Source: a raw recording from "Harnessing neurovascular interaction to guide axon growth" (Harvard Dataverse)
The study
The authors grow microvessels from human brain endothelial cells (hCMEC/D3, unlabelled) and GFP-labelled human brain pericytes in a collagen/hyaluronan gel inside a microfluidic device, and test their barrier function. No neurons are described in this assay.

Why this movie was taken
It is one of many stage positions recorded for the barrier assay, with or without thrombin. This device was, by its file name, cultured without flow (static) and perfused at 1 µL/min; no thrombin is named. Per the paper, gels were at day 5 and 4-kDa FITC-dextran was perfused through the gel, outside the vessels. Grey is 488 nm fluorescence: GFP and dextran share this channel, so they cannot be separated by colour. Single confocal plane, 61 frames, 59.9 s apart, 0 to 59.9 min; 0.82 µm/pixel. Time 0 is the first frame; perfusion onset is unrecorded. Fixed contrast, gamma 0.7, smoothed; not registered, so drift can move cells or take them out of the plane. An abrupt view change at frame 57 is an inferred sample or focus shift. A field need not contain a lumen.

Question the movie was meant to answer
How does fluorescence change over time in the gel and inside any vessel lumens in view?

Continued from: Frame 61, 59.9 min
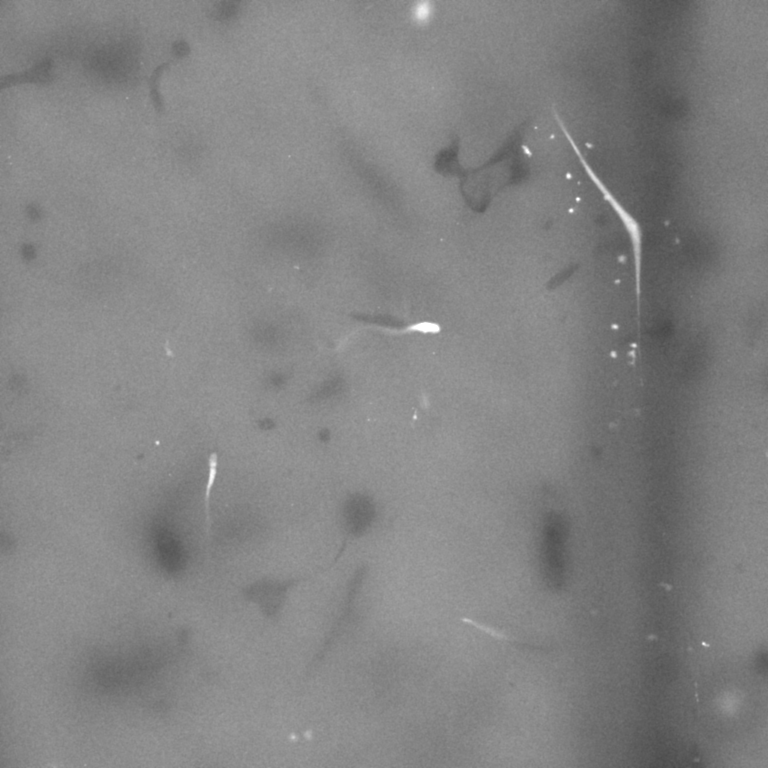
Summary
The gel holds GFP pericytes and unlabelled endothelial cells, and is meant to test whether vessel walls keep small dextran out of their lumens. At 0 min the gel is nearly black and only GFP-bright cells, probably pericytes, show. Dextran brightens the matrix faintly by about 2 min and clearly by 3 min, probably carried partly by perfusion. Uptake is steepest at 4 to 5 min and then slows steadily; the gel is half filled by 12 to 14 min, reaches about 90% by 36 to 37 min and is flat from about 46 min. Beyond the straight boundary, cell-bearing gel fills later (half its final level at about 24 min) and stays dimmer, darkest beside the edge. That gap narrows through 53.9 min, so delayed delivery contributes; it nearly closes when the view shifts, so shading probably adds to it. Cells that exclude dextran appear as shadows and stay dark, which fits intact membranes. Several dim GFP profiles turn from bright to dark in place as tracer outshines them, so their fading is not retraction; other changes fit focus drift. An abrupt shift at 54.9 to 55.9 min brings different cells into view, so the later dimmer gel is not washout.

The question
The movie answers this partly. For the gel the answer is clear: fluorescence is near zero at 0 min, rises fastest at 4 to 5 min, then ever more slowly, and is flat from about 46 to 53.9 min. The frames at 0, 5, 15, 38.9 and 53.9 min show this. Frames from 54.9 min on cannot be joined to that curve. For lumens there is no answer. The largest shadow and the broken chain stay darker than the gel through 53.9 min (the largest holds at about 60% of the gel's signal throughout), but neither shows a wall around a hollow centre, and solid cells would look the same. The patch between the linked cells at 59.9 min is also unconfirmed. Endothelial permeability therefore cannot be measured here.

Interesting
1. Some shadows are GFP cells. A thin streak in the upper gel (bright at 0 min, dark by 9 min), a pericyte's long process and a short cell in the lower gel (both dark by 38.9 min) switch from bright to dark in nearly the same place. Confidence is high for the streak and good for the other two, where a neighbour or focus drift may contribute. Shadows therefore cannot be assigned to endothelium, and bright profiles that end at dark ones (38.9, 53.9 and 59.9 min) may be pericyte–endothelial contacts or parts of one cell. Z-stacks with a far-red dextran and CD31 and PDGFRβ staining would decide.

2. At 59.9 min a long pericyte bends at the boundary and runs along it. The edge may guide the cell through stiffness or matrix alignment. Another static field of this dataset also shows GFP cells lined up along a gel edge, so the pattern recurs, but the cause is a guess. Orientation could be measured against distance from the edge, with collagen reflection imaging and a softer or differently shaped edge.

3. Two tracer-excluding bodies share thin arms around a slightly darker patch (59.9 min), possibly an early endothelial network. Confidence is low, because thin cytoplasm would look similar and the cells could be GFP-poor pericytes. VE-cadherin staining, z-stacks and time-lapse over days could show whether a lumen forms.

